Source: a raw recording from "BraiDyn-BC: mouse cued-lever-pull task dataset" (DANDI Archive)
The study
25 water-restricted, head-fixed mice learned over 15 sessions to pull a lever with the right forelimb within 1 s of a tone and hold it for water, during wide-field cortical calcium imaging. The dataset asks how cortex-wide activity relates to movement and to behavioural change in learning.

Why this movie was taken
It is one of many routine recordings, not chosen for its content. Female VG1-GC#109 (VGluT1-Cre::Ai162, 134 days old), awake, day 14 (58 of 118 trials rewarded). GCaMP6s in excitatory neurons, through intact skull, reports population calcium, not single cells. Left: blue-excited fluorescence. Right: blue minus violet dF/F (brighter = more active), against each pixel's 25th percentile in the clip, -10.6% (black) to +16.3% (white); some blood-flow signal remains on vessels. Olfactory bulbs top, visual cortex bottom, left hemisphere left. 199 frames, 0-59.4 s, nine raw frames averaged each (about 0.3 s). Scale not recorded. Tones: 3.9, 54.0 s (successful), 33.8 s (missed). Water: 4.4, 54.4 s. Pull bouts: 0-0.6, 4.4-9.8, 12.1-16.4, 19.3-25.0, 26.5-30.1, 38.7-45.9, 48.9-50.0, 54.4-59.4 s. Licking is frequent, including 4.1-9.5, 34.0-35.2 and 54.2-59.2 s. Load-sensor movement (2 s means): highest 24-26 s, lowest 32-34 s.

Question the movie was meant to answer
Does cortical activity change around tones, pulls, licking, water or body movement, and if so where and when?

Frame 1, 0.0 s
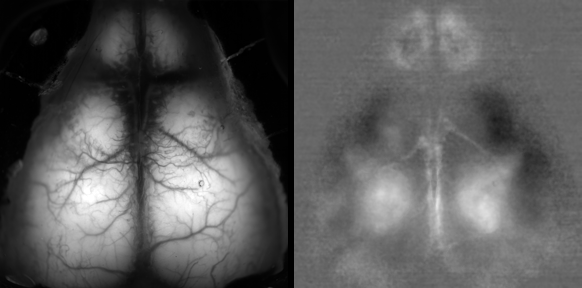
We are looking at the dorsal cortex of an awake mouse: excitatory neurons in both hemispheres, with the olfactory bulbs in front and visual areas at the back. When these neurons fire, calcium enters and GCaMP6s brightens within a fraction of a second but fades more slowly, so each area's signal is a smoothed trace of population activity, including dendrites and axons. In the task, sound must be linked to a right-forelimb pull, whose descending command arises largely in left motor cortex; limb, mouth and reward feedback then return to cortex. The recording tests whether those events, or general body movement, recruit distinct areas.

The clip opens during a brief pull, before any tone, and cortex is already unevenly active. A large patch in each hemisphere, probably limb and trunk somatosensory cortex, is well above its own baseline, while anterolateral frontal cortex is below it, more strongly on the right. The near-symmetry of the patches suggests whole-body or postural feedback rather than the right forelimb alone, although left frontal cortex holds a faint medial spot without a clear partner. The olfactory bulbs are mildly raised, perhaps with sniffing. The bright midline sinus and its branches probably reflect residual blood-volume signal. One frame cannot show whether this state began with the pull.

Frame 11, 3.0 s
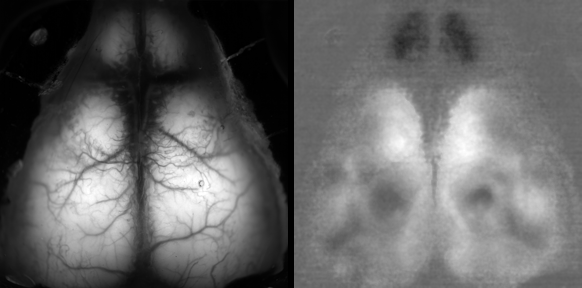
Cortex switches from a movement-associated pattern to a medial one as the pull ends. The presumed limb-trunk somatosensory patches stay active through the end of the pull at 0.6 s, weaken by 0.9 s and are below baseline by 1.5 s, as expected if limb and postural feedback stopped and calcium then cleared. This timing supports the earlier feedback reading, though a single pull cannot prove it. They are lowest around 2.1-2.4 s.

From about 1.8 s, medial frontal cortex, probably secondary motor cortex, rises in both hemispheres, reaching about 13% above baseline at 3.0 s, and a midline posterior band, probably retrosplenial cortex, joins it. By 3.0 s lateral and visual cortex have recovered and the limb-trunk cores are back near their own baseline, still less active than their surroundings. The olfactory bulbs drop, perhaps with altered sniffing.

No tone, pull or lick contact is recorded and body movement is low, so the rise is internally generated or tied to a movement the sensors miss; expectation or withholding is possible. In head-fixed mice that walk spontaneously, anterior secondary motor cortex also activates further at stopping (PMC10120783), so a post-movement change of state is another candidate. The midline vessels lose their bright signal, so blood flow may contribute to the slower part.

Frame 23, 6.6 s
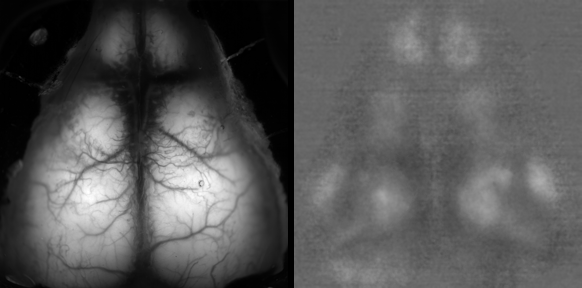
The tone, first licks and rewarded pull replace the medial waiting pattern with a sensorimotor one. Before the tone, medial frontal cortex stays high while the limb-trunk cores sink further at 3.6 s. They begin to recover in the frame containing the tone (3.9 s) and are above baseline by 4.2 s, about when licking starts (4.1 s) and no later than the recorded pull (4.4 s), so tone, licking and body movement all come before lever feedback can be the sole cause. Most of cortex rises with them, left visual cortex most, perhaps through arousal or eye movement.

The left limb-trunk focus is strongest at 4.8-5.1 s, about twice the right. It lies opposite the pulling limb, so right-limb feedback may add to bilateral posture, but its centre is in the posterior part of the limb field, where hindlimb or trunk input is as likely as forelimb. Anterolateral frontal and lateral bands also rise, probably mouth areas engaged by licking, while medial frontal cortex falls, which fits preparation or withholding ending.

Visual activity stays high, mainly on the left, until about 5.7 s. Most of the response fades by 6.0-6.6 s although pull and licking continue, so the strongest response follows onset. Weaker limb and far-lateral patches persist, the left bias gone. The olfactory bulbs, low until 5.4 s, rebound, perhaps with changed sniffing.

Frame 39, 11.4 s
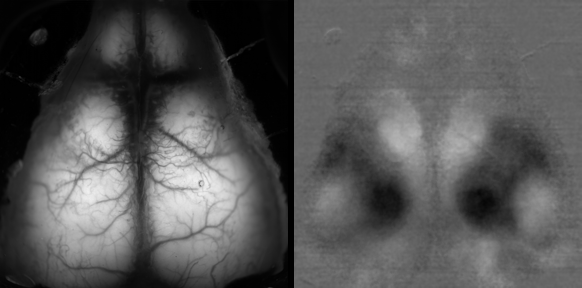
The medial waiting pattern returns after the mouse releases the lever and stops licking. During the held pull, the limb-trunk areas fall below baseline by 7.8 s and are lowest near 8.4 s, so they probably follow limb and body movement more than a steady hold. Frontal cortex rises on both sides, peaking near 8.4-8.7 s while licking continues, and faint edges outside the brain suggest a brief body movement then. The far-lateral patches persist, stronger on the right.

The limb-trunk areas recover from 8.7 s and are above baseline by 9.3-9.6 s, before licking (9.5 s) and the pull (9.8 s) have ended, so renewed body movement or a change of grip is more likely than release itself. Most of cortex then drops by 10.5 s, sparing a small strip beside the right limb patch. The olfactory bulbs stay high, which argues against a uniform imaging artefact, then fall by 11.4 s, perhaps as sniffing changes.

At 11.1 s presumed mouth and anterolateral frontal areas are as low as the limb-trunk cores. By 11.4 s medial frontal cortex is high and lateral cortex, possibly whisker-related, has recovered, while the cores stay deeply low and body movement is weak. As at 3.0 s, this follows one pull and precedes another (12.1 s, uncued), so a post-movement state, preparation and withholding all remain possible.

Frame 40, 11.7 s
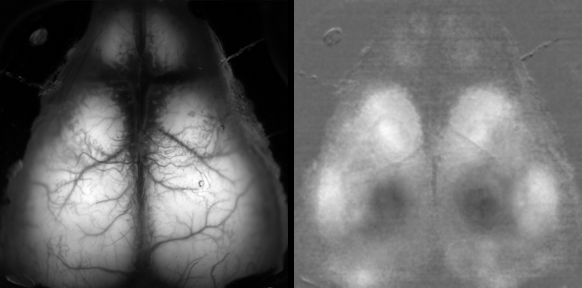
Cortex shifts from the medial waiting pattern to broad activation in about 0.3 s, just after licking begins (11.6 s) and roughly 0.4 s before the uncued pull at 12.1 s. Anterolateral frontal cortex changes most, going from below baseline to about 10% above it, so activity spreads forward and sideways from the medial patches. Both hemispheres take part, with the brightest frontal focus on the left, opposite the pulling forelimb. No tone triggered this, so it is self-initiated, but licking and preparation of the pull start too close together to separate.

The far-lateral patches brighten on both sides, and the presumed mouth areas recover from their deep low, which fits lick-related tongue, jaw and whisker activity. Sharper edges on vessels and on structures outside the brain show a slight shift, probably from body or head movement at the same moment. Limb-trunk cores rise too but stay just below baseline, so strong limb feedback has not arrived, although the left anterolateral border of the limb field is already active. A small left visual focus also appears, perhaps from arousal or eye movement. The speed suggests neuronal calcium more than blood flow. In mice that pull a lever at will, licking and paw movements are closely tied to the pulls (PMC9671502), so this overlap is expected.

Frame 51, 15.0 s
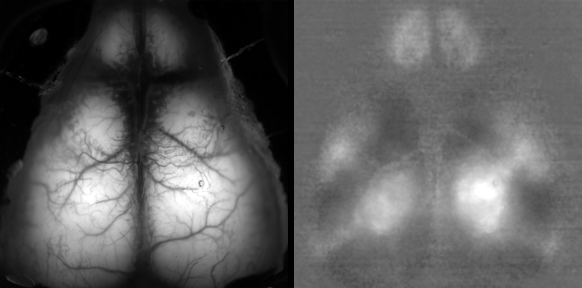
The uncued pull and licking switch cortex from frontal activation to limb-trunk activation, as in the rewarded pull. At 12.0-12.3 s, around lever movement at 12.1 s, frontal activity falls sharply and the limb-trunk field rises above baseline, first at its left anterolateral border, opposite the pulling limb, where forelimb input is likely. By 12.9 s the right side has overtaken it, and both patches are strong by 13.2 s while left medial frontal cortex sinks slightly below baseline and the right stays near it. This order fits preparation or lick onset giving way to movement and sensory feedback, without needing tone or water.

This time the limb-trunk response lasts to 15.0 s and is stronger on the right, opposite the non-pulling side. Right-forelimb feedback alone cannot explain it; left-limb bracing, trunk movement or posture probably contributes. The earlier held pull lost this signal while body movement was only moderate; here movement is high, so it remains a better explanation than holding itself.

Anterolateral presumed mouth areas stay active, through and between short lick bouts, while the far-lateral patches fall to baseline and slightly below it by 15.0 s, perhaps as whisking decreases. The olfactory bulbs rise abruptly by 12.9 s, peak at 13.5 s, nearly lose the rise by 14.1 s and partly recover, possibly with changed sniffing.

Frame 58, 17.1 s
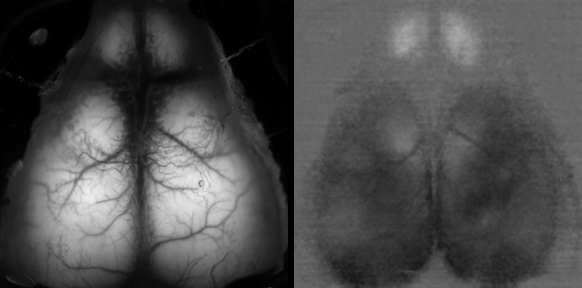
Cortex winds down the pull in stages, then falls into a nearly cortex-wide trough after release. The limb-trunk patches, still strong at 15.3 s, weaken from 15.6 s on the right and 15.9 s on the left, and break into smaller foci by 16.2 s, before the pull ends at 16.4 s, so their drive fades while the lever is still held or being released. Far-lateral cortex, slightly low at 15.0 s, is back above baseline by 15.3 s as a lick bout begins (15.1-16.4 s) and is brightest at 16.2-16.5 s, with a sharp right focus; licking, with any whisking that accompanies it, is the likeliest drive.

Most of cortex then drops below baseline by 17.1 s, after pull and licking have stopped together. A similar drop followed the rewarded pull at 10.5 s, so water is not required; reduced movement-related drive or arousal is likely, and body movement falls to about a third of its level during the pull. The midline vessels turn from bright to dark, so blood volume may deepen the trough. Again the olfactory bulbs rise as cortex falls, perhaps with renewed sniffing, which argues against uniform dimming.

A left medial frontal focus is spared, with a weaker right counterpart, possibly the waiting pattern re-emerging.

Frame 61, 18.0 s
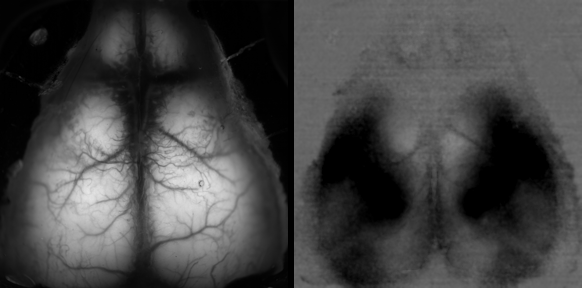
The medial waiting pattern re-forms, this time because movement-related cortex goes quiet rather than because medial frontal cortex rises. The diffuse trough at 17.1 s becomes regional by 17.4 s, and by 17.7-18.0 s the presumed mouth areas, anterolateral frontal cortex and limb-trunk cores form one deep, nearly symmetrical low. With no pull or lick contact under way and little body movement, loss of limb and mouth feedback probably lets calcium clear. Active suppression is also possible: in mice withholding licks, tongue-jaw cortex is transiently suppressed, which helps prevent premature licking (PMC8285666); this reporter cannot show inhibition directly. The low follows cortical areas rather than vessels, which favours neuronal calcium over blood flow.

Left medial frontal cortex stays at about its baseline throughout and the right, slightly below, recovers partly by 18.0 s. The presumed retrosplenial band stays low, unlike in the earlier waiting periods, and medial visual cortex only starts to recover at 18.0 s, while posterolateral cortex stays lower. The olfactory bulbs fall from high to about baseline, as they fell when this pattern appeared at 3.0 and 11.4 s. Slower sniffing and bodily stillness may therefore accompany this state, ahead of the next uncued pull at 19.3 s.

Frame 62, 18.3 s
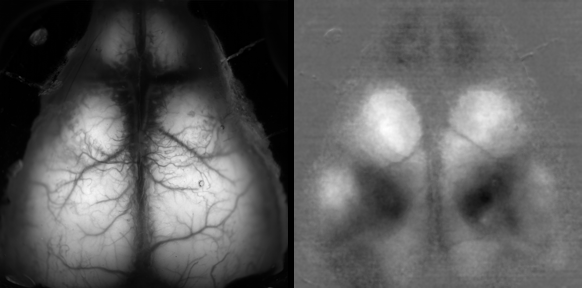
Frontal cortex activates abruptly in both hemispheres, about 1 s before the next uncued pull at 19.3 s. Within 0.3 s, medial frontal cortex goes from near baseline to about 10% above it, and anterolateral frontal cortex swings even more, from deeply low to similarly active, with the brightest focus on the left, opposite the pulling forelimb. This resembles the surge at 11.7 s, but no lick contact is recorded until 19.1 s, so completed licking is not required. Self-initiated preparation is possible, though the longer lead (1 s versus 0.4 s) means the surge does not trigger the pull at a fixed delay. Whisking, a tongue movement that missed the spout or a postural adjustment could also drive it.

Far-lateral patches, possibly whisker-related, brighten too, more on the left, and the presumed mouth areas climb out of their trough. Limb-trunk cores only partly recover, the right staying lowest, so strong limb feedback has not arrived. The olfactory bulbs fall further, which argues against uniform brightening; faint edges outside the brain suggest slight movement, too small to explain these broad patches but a sign that the animal shifted as the surge began.

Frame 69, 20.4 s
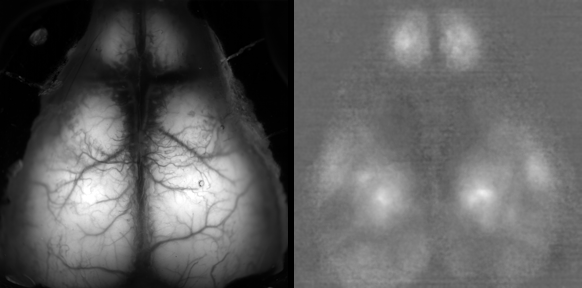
The two parts of the frontal surge separate. Anterolateral frontal cortex, like the limb-trunk, presumed mouth and posterolateral areas, sinks again by 18.9 s, while medial frontal cortex dips only briefly at 18.6 s and is again about 9% above baseline on the left and 6% on the right. Medial frontal activity is thus largely sustained until the pull, as preparation would require, whereas the anterolateral part looks like a transient, perhaps an aborted attempt or a brief unmeasured movement.

A second change comes at 19.2 s, around lick onset (19.1 s) and pull onset (19.3 s). Medial cortex brightens from secondary motor to retrosplenial and medial visual areas in both hemispheres, far-lateral patches rise, and limb-trunk cores begin recovering. Licking, arousal or late preparation could drive it, and 0.3 s averaging cannot separate command from first movement.

By 19.8 s medial frontal activity has largely faded and limb-trunk foci are active, repeating the earlier frontal-to-sensory handover. The left focus is initially stronger, fitting right-limb feedback; by 20.4 s the right is at least as bright, so bracing or posture probably contributes. Far-lateral cortex stays active, more on the right, while the olfactory bulbs climb strongly, perhaps with renewed sniffing.

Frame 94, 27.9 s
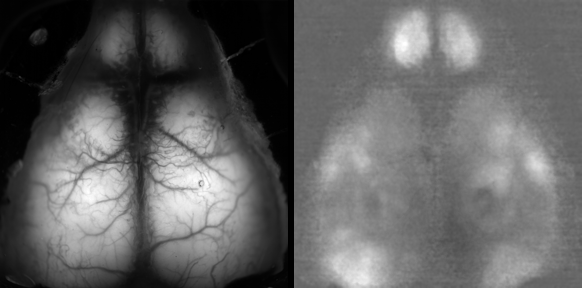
Cortex sustains body-related activity through the long pull, then carries a weaker limb signal into the next one. Limb-trunk patches broaden by 21.6 s; from 22.5 s a compact left focus is strongest, opposite the pulling limb, while anterolateral frontal cortex is low on both sides. The focus lies in the posterior limb field, where the anterolateral, presumably forelimb, part shows no left bias at first, so hindlimb or trunk input probably adds to bilateral postural drive. The frontal low may reflect reduced drive or inhibition.

Medial frontal cortex recovers first, by 24.0 s. Limb-trunk cortex stays broadly active at 25.5 s, after the lever is released (25.0 s) but while body movement is highest, so movement explains it better than holding. Bright midline vessels suggest some blood-volume contribution.

The posterior limb patches then weaken from 25.8 s and by 26.7 s, just into the next pull, are down to about a third, with a brief partial recovery at 27.0-27.3 s before another low at 27.9 s; their anterolateral borders stay clearly active. No frontal-to-limb handover marks this pull. Far-lateral, presumed mouth and posterolateral visual areas are prominent instead, during a lick bout (26.1-28.0 s), so mouth movement is a likely drive, with whisking or arousal. The bulbs, low at 25.5 s, rebound, possibly with sniffing.

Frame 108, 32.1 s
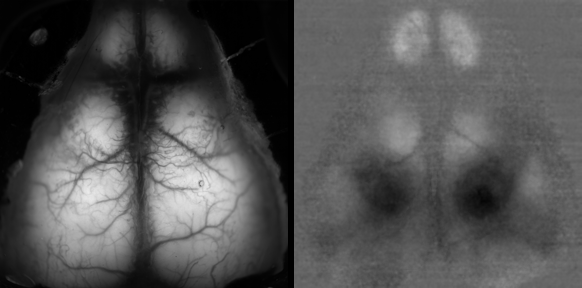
Cortex passes from late limb-trunk feedback into the medial waiting pattern, now tied to stillness. During the pull, posterior limb-trunk areas regain strength by 28.5 s after their weak start, so feedback was reduced rather than absent. They stay active until release at 30.1 s. Presumed mouth areas peak at 28.5 s, after licking stops (28.0 s), dip and rise again near 29.7 s, and far-lateral patches waver.

By 30.6 s, anterolateral frontal, mouth and far-lateral cortex surge bilaterally, with the strongest focus far-lateral on the left, just as a new lick bout begins (30.5-31.3 s). No pull follows until 38.7 s, so this surge is not pull preparation; licking, with accompanying whisking or postural movement at release, is the best supported drive, and edges outside the brain indicate slight motion. The midline vessels are bright around then, so blood volume may contribute.

Activity wanes by 31.5 s as licking ends, and by 32.1 s limb-trunk cores are deeply low while medial frontal patches remain active. Body movement is lowest from 32 s, supporting lost movement drive. The bulbs are still raised at 32.1 s, so, contrary to my 18.0 s note, this state can begin before bulb activity falls.

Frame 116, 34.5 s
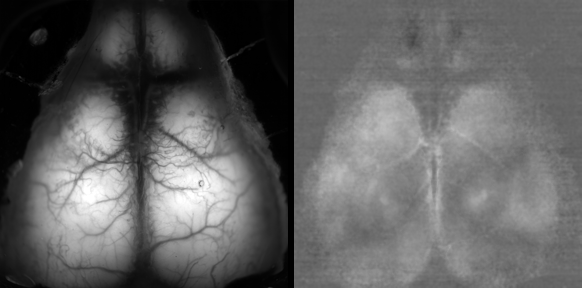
The mouse sinks into a deep, still waiting state, then cortex activates around a missed tone without producing a pull. By 32.4 s the low extends from the limb-trunk cores into presumed mouth areas. It eases only slightly at 33.0 s and is widest at 33.6 s, while medial frontal cortex, after a dip at 32.4 s, and the presumed retrosplenial-medial visual band stay at or above baseline. With body movement at its minimum and no licking, lost sensory drive is probable; active inhibition is possible.

Medial frontal cortex strengthens in the frame beginning at 33.9 s, 0.1 s after tone onset, and by 34.2 s, after the first licks (34.0 s), anterolateral frontal and far-lateral cortex surge bilaterally. Sound, arousal, whisking and licking cannot be separated here, but the mouse did lick to this tone. The surge shows cortex was not unresponsive on this miss, and that such surges are not specific to pulling.

By 34.5 s frontal activity is more lateral and diffuse, with only small limb-trunk foci, brighter on the right. At this delay the rewarded tone had already evoked stronger limb patches, so limb activity is slower or weaker here. The bulbs fall until 34.2 s, then partly recover; bright midline vessel edges suggest blood-flow or motion residue.

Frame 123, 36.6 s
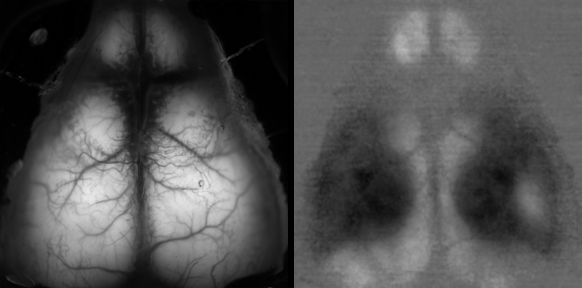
Cortex runs the frontal-to-limb sequence after the missed tone without a recorded pull, then drops back into the medial waiting pattern. Limb-trunk patches strengthen on both sides from 34.8 s to a peak near 35.4-35.7 s while frontal activity fades. Body movement is high in this period although the lever stays still, so lever movement is unnecessary; posture, stepping or a paw movement off the lever probably drives the response, alongside licking.

Visual cortex brightens bilaterally by 35.4 s, perhaps through arousal or eye movement, and the bulbs climb to a peak around 36.0 s, probably with sniffing, about half a second behind the limb areas. Limb-trunk activity outlasts the licking (to 35.2 s) and weakens by 36.0 s, when small presumed mouth-area foci have strengthened.

By 36.6 s limb-trunk and mouth areas are deeply low, and medial frontal and retrosplenial cortex stand out again. A right far-lateral patch, bright at 36.3 s, is spared without a left partner, perhaps reflecting left-whisker input. This fast, regional fall favours neuronal calcium over blood flow.

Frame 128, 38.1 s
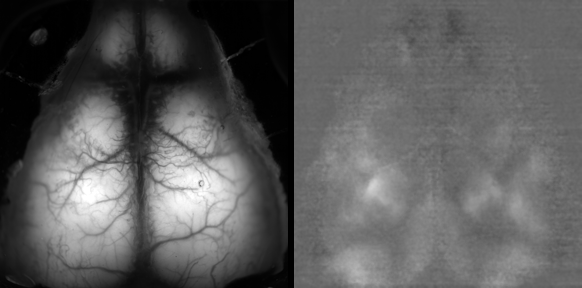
The medial waiting pattern deepens, then gives way to limb activation with licking, before the lever is recorded moving. Limb-trunk and presumed mouth areas reach their lowest level of this stretch at 37.2 s, while left medial frontal cortex stays just above baseline; medial frontal activity is clearest on both sides at 37.5 s. The low then lifts within about 0.6 s, as a lick bout starts (37.5-38.5 s), faster than blood flow would usually change.

By 37.8 s small limb-trunk foci emerge, and by 38.1 s the left one is sharpest and strongest, opposite the pulling limb, as medial frontal activity fades toward baseline. The next uncued pull starts only at 38.7 s, so this focus probably reflects right-paw repositioning, grip or bracing, or local sensorimotor preparation, together with the body movement of licking. Limb activation can therefore precede lever movement, and here licking began without the strong anterolateral frontal surge seen in other bouts.

The right far-lateral patch persists and a weaker left counterpart appears, perhaps with whisking. Visual cortex also rises on both sides. The bulbs fall below baseline by 37.5 s while cortex recovers, arguing against uniform brightening.

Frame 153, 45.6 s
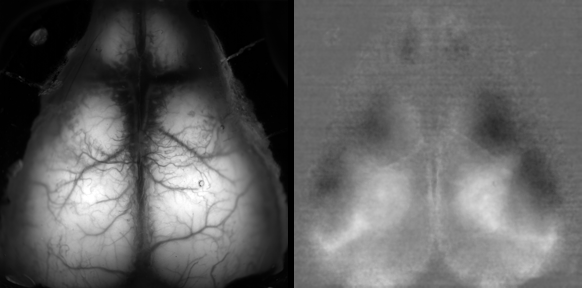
Cortex stays engaged through this long uncued pull, but the active areas keep changing, so a steady grip alone cannot explain the pattern. By 39.3 s, after lever movement at 38.7 s, limb-trunk patches are active with a sharper left focus, frontal cortex is low on both sides, and the bulbs are strongly raised, perhaps with sniffing. Near 40 s the anterolateral limb field becomes stronger on the right, so the side bias is brief. Bright midline vessels suggest some blood-volume contribution.

By 42.0 s, during a lick bout (41.8-42.7 s), frontal cortex has recovered, far-lateral patches have joined and right visual cortex is bright. At 43.2 s activity concentrates at the anterolateral border of the limb patches on both sides, strongest on the right, perhaps forelimb or mouth somatosensory cortex. Sharpened edges outside the brain hint at body movement, so regripping or bracing is plausible.

At 44.7-45.0 s visual cortex and posterolateral strips flare on both sides while the lever is still held, perhaps with eye movement, whisking or arousal. By 45.6 s, just before release, the strips and broad limb-trunk patches remain active, while anterolateral frontal and lateral areas are low, more on the right. This resembles the opening pull near its end, perhaps a shared release posture with little mouth or whisker drive.

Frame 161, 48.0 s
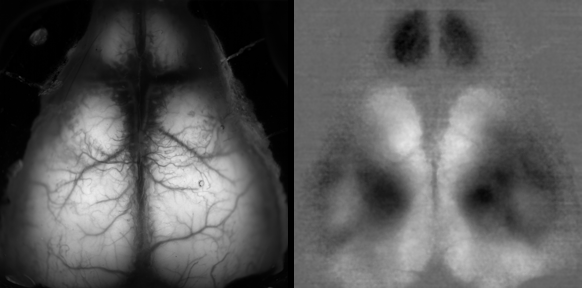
The medial waiting pattern rebuilds after release, here in steps: limb drive fades, frontal cortex activates, then retrosplenial cortex joins as the limb areas sink. The limb-trunk patches outlast the lever signal at 45.9 s but are much weaker by 46.5 s, consistent with ending limb feedback and calcium clearance. Medial frontal cortex surges on both sides by 46.8 s and peaks near 47.1 s, before the limb cores fall deeply, so this pattern involves a real frontal rise as well as lost movement drive. A right far-lateral patch flares briefly, perhaps with left-whisker input.

By 47.7-48.0 s the limb-trunk cores are deeply low, the presumed retrosplenial band and medial visual cortex are active, and frontal activity is easing. The surge follows release by about 1 s and leads the next pull (48.9 s) by about 2 s, so a post-movement state change is as plausible as preparation. The olfactory bulbs become deeply low, perhaps with slower sniffing, and the midline vessels darken, so blood volume may contribute to slower changes.

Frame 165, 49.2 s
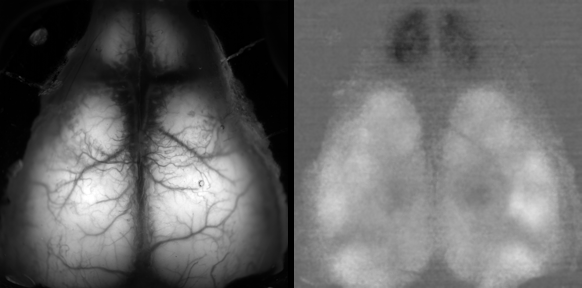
Cortex drops to the bottom of its waiting state, then starts a short uncued pull with frontal and lateral areas leading the limb areas. By 48.3 s the low deepens and spreads from the limb-trunk cores into presumed mouth and far-lateral cortex, and medial frontal activity dips. It then climbs again from 48.6 s to about 11% on the left and 10% on the right at 48.9 s, close to its earlier peak. The surge at 47.1 s was therefore not a steady ramp, but medial frontal cortex is active again just before and at this pull, so preparation remains possible beside a post-release state.

Around lick onset (48.8 s) and lever onset (48.9 s) the low lifts within about 0.3 s, and the far-lateral patches flare, more on the right, probably with licking and with whisking that favours left-whisker input. By 49.2 s that activity has spread forward along both lateral margins, presumed mouth areas have joined as licking continues, and paired posterolateral visual foci appear, perhaps through arousal. Medial frontal cortex no longer stands out. Limb-trunk cores are modestly above baseline but less active than their surroundings, so strong limb feedback has not arrived.

This resembles the 26.7 s pull start. The bulbs stay low but begin recovering.

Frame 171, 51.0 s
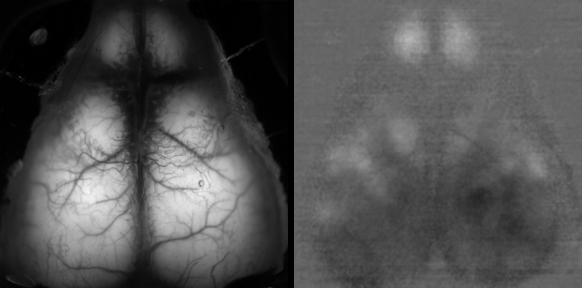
The short pull ends with a delayed limb and mouth-area response, then cortex falls into a post-movement trough. Medial frontal cortex weakens by 49.5 s, with a brief return on the left at 49.8 s, and the right lateral activity shrinks to smaller foci while posterolateral visual foci persist. Limb-trunk activity builds gradually, the left anterolateral part ahead of the right, and is clear on both sides by 50.1 s, as the lever is released (50.0 s), so release or posture feedback probably adds to the initial pull.

By 50.4 s the anterolateral bands peak, strongest on the right, and outlast the fading limb patches at 50.7 s. They probably include mouth or forelimb somatosensory cortex. Lick contacts ended at 49.9 s and no water came, so the peak is a late response, perhaps to tongue and jaw movements that no longer reach the spout, or slow calcium decay after the bout.

By 51.0 s posterior and limb cortex is low, deepest in the right limb core, sparing a left medial frontal focus. This closely resembles the 17.1 s trough, which also followed the end of a pull and a lick bout. The bulbs swing from deeply low to strongly raised by 50.7 s, perhaps with renewed sniffing, again arguing against uniform dimming.

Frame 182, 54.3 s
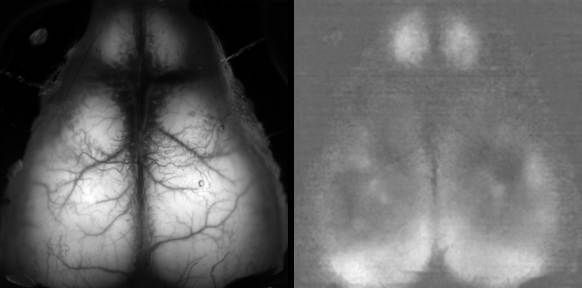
Cortex passes through another deep trough, comparable to that at 18.0 s, then becomes active before the tone, so this successful trial starts from a different state than the first. By 51.6 s the low covers limb-trunk, mouth and lateral cortex, deepest on the right. Frontal cortex recovers bilaterally by 52.2 s, as a lick bout begins (52.2-52.9 s), while the limb cores stay low, briefly resembling the waiting pattern.

From 52.5 s paired visual areas rise, strongest on the left, with left limb cortex. By 53.7 s both limb-trunk areas are moderately active, along with a right far-lateral patch, and medial frontal cortex has returned to baseline. No pull or tone explains this; the lick bout and its body movement can account for the start, while posture, paw movement, whisking, arousal or eye movement could sustain it.

Limb activity dips at 54.0 s. By 54.3 s, just after the tone (54.0 s) and first licks (54.2 s), it begins to return and visual activity extends abruptly into medial visual and presumed retrosplenial cortex. Because lateral visual activity preceded the tone, sound did not start it, though sound, arousal or licking may have broadened it. The medial waiting pattern is therefore not required immediately before a successful pull. The bulbs, near baseline at 52.2 s, are again strongly raised, perhaps with sniffing.

